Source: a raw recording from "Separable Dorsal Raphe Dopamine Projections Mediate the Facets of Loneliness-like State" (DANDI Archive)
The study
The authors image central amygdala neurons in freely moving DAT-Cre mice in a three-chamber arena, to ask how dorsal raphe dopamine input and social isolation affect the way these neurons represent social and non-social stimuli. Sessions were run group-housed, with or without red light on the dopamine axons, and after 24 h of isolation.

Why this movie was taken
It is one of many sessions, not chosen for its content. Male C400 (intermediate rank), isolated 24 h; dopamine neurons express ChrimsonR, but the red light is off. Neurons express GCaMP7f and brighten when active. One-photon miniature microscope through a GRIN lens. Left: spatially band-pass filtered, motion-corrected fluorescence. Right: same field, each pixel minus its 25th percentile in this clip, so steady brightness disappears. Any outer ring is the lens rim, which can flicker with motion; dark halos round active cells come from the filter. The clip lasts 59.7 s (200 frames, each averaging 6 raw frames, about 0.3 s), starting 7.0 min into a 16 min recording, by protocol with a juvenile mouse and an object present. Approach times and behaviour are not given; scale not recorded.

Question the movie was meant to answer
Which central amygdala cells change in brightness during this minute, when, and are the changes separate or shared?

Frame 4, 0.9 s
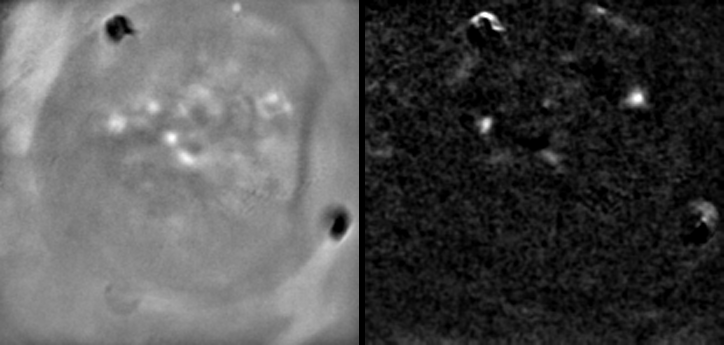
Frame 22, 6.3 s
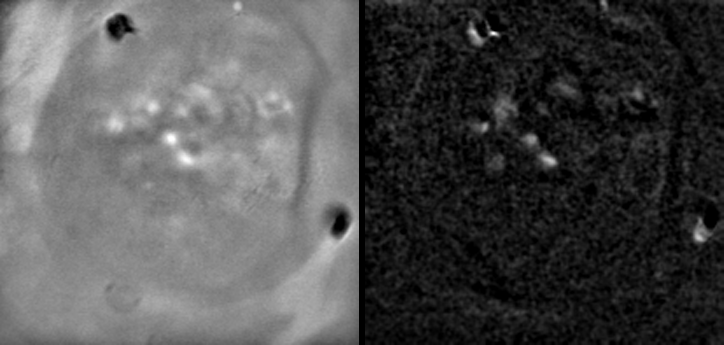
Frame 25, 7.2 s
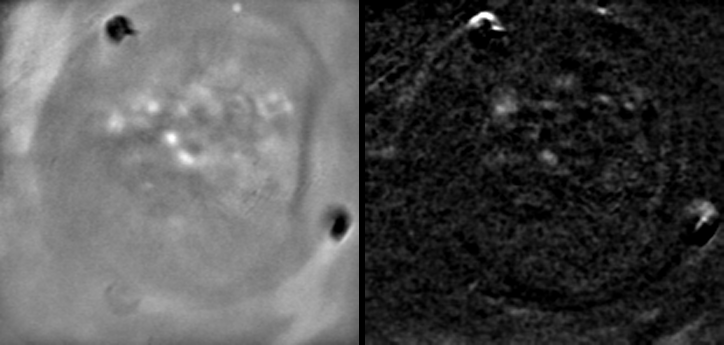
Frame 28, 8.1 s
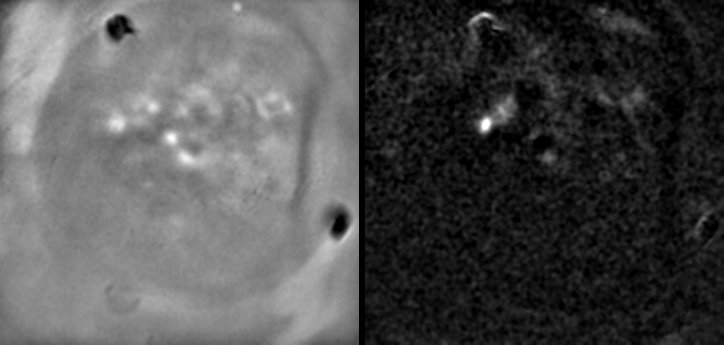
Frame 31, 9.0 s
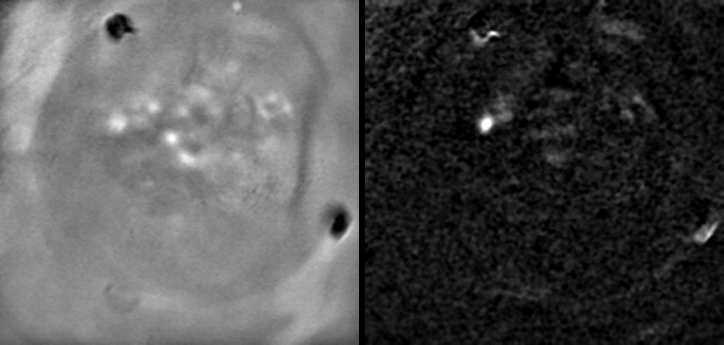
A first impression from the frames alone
A steadily bright spot drops below its own baseline while the left-hand neuron is high. Seen: a compact dark patch sits at nearly the same place at 0.9-3.3, 8.1-8.4 and 17.7-18.6 s, all times when the left-hand neuron is clearly raised. The notes followed only increases, and baseline subtraction hides tonic firing. Known: central amygdala neurons are largely GABAergic and inhibit one another. Inference: a tonically active cell may pause while another bursts. Against this, the filter makes dark halos, the lower central cell is also bright at 0.9-3.3 s, and this same edge turns bright at other times, as small displacement would do.

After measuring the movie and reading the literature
Dark edge on a bright cell, cause unproven
One edge of a bright amygdala cell really does darken at times, but the cell as a whole was not seen to dim, only three of six bursts of the left-hand neuron were followed by darkening, and tissue movement and an overlapping source are likelier than one neuron silencing another, although a weak link to that neuron remains.

The reader proposed that a steadily active amygdala neuron pauses while its left-hand neighbour bursts. What is seen is narrower: one flank of one cell darkens in all three named windows, by 3.5 to 7 units against noise of about 0.4. What is untested is cause. Unfiltered, unclipped data for the full session and any silencing experiment were not available, so inhibition cannot be tested directly here.

The count speaks against a burst-locked pause. In uncorrected data, 3 of 6 left-hand onsets are followed by darkening (p = 0.08), the strong burst at 29.4 s by none, and the first dip is deepest before the first full burst. The loss is one-sided, and the opposite flank stays flat or brightens. The core shows no clear fall, though display clipping could hide a small one.

One result goes the other way. When shifts measured in four outside regions are regressed, all six onsets are followed by a decrease (p = 0.004) and the correlation is -0.49; with the nearest surround alone it is 3 of 6 and -0.32. A link between flank and neuron therefore remains, and depends on how movement is modelled.

Two ordinary processes have support. Movement: the 17.7-18.6 s dip fits a shift of about 0.4 display pixels. Overlap: the early dips fit a compact spot better than a shift, and that place brightens at 11-13 s. Movement measured outside explains at most 30% of the flank in this clip, so it is not the whole answer. Filter halos are far too weak.

The same mouse's other sessions give a mixed result. In rec_16122106 the flank is darker after 5 of 6 onsets, but opposite flanks mirror each other, surrounding tissue moves along, and its shift accounts for 66% of flank variance. After that correction 2 of 6 onsets remain negative, yet slow correlation stays at -0.41. In rec_16122107 the upper cell shows 5 of 9 (p = 0.06), while the same-side flank of the lower cell shows 8 of 9, and 7 of 9 corrected. The same direction on two cells suggests displacement to me, but does not prove it.

The source paper, read by passages, reports no cell-to-cell opposition that I found. Reciprocal inhibition between central amygdala cell classes is known (PMC8260764). Nothing new is established. I favour movement plus an overlapping source at about 70%, inhibition of the upper cell or a hidden neighbour at about 12%, and the claim should not go beyond this one flank in this one mouse.

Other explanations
1. Inhibition of a tonically active upper cell or hidden neighbour during left-hand bursts, about 12%. For: residual correlation in 2 of 3 sessions after outside shift is regressed; 6 of 6 onsets in the main clip after four-region regression (p = 0.004); spatial specificity; 7 of 9 for the lower cell's flank in rec_16122107. Against: 3 of 6 uncorrected and with surround alone; 2-3 of 6 corrected in rec_16122106; upper cell in rec_16122107 unconvincing (5 of 9); opposite flank correlates positively (+0.24 main, +0.59 in rec_16122106), which a dimming cell would not give; stronger r with R1; same lower-right direction on two different cells. Causal test (silencing or spikes) not possible here.

2. Focus or axial motion, about 10%. Sharpness terms correlate weakly with the spot trace, r -0.21 to -0.28, and one ring-like region is high early. Not excluded.

3. Shared slow trends or behaviour, without local connection, about 7%. Flank, R1 and lower cell relax over the first 10 s; uncorrected raw r after 20 s is -0.05. Against: r after 20 s is -0.36 when global motion terms are regressed, and the high-pass correlation persists.

4. Filter halo, 1% or less as main cause. Beyond 16 display px, real bursts of about 19-24 units give at most -0.8 units; the lower cell predicts about -0.3 against -6 to -7. The left-hand neuron is over 50 px away.

Display clipping could hide core changes but does not make the flank decrease.

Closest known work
PMC8260764 (opened), the nearest: single units in mouse central amygdala; states that CElon and CEloff neurons can inhibit each other and shows CEloff units lowering activity to a conditioned stimulus. Same: pausing amygdala neurons. Differs: spikes, fear conditioning, many cells. Left as new here: nothing established; only an untested correlation between one flank and one neuron.
PMC5871355 (opened): CNMF-E; strong spatial overlap and large background in one-photon microendoscopy. Same: overlap can mislead pixel readings. Differs: not this displacement case.
PMC12316461 (opened): source paper; no cell-to-cell inhibition analysis found by word search.
PMC10488222 (opened with search words, no match): not used.
PMC9174674 (not opened; abstract): says on and off cells in central amygdala inhibit each other.

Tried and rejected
Withdrawn from my first draft: that the relation vanishes in rec_16122106 once displacement is removed (circular regressor; independent regressors leave -0.41 to -0.49), and the rec_16122107 result as one for the upper cell (it was the lower cell). Filter halo: rejected as main cause. Whole-field shift as sole cause of the early dip: rejected. Sharpness as main cause: weak. Spot trace after shift and scale removal: unreliable at 19-30 s because the clipped core distorts the fit.

Could processing make it? Baseline subtraction can: a source less bright early than its own 60 s median looks like a dip. Band-pass filtering gives only shallow halos. Averaging six frames blurs movement within 0.3 s and prevents ordering of faster events. The 60 s excerpt gives six onsets and inflates slow correlations. Piecewise registration could distort local position; not testable from these files. Circular-shift and random-time nulls are approximate, and several variants of the onset test were run without correction for that.

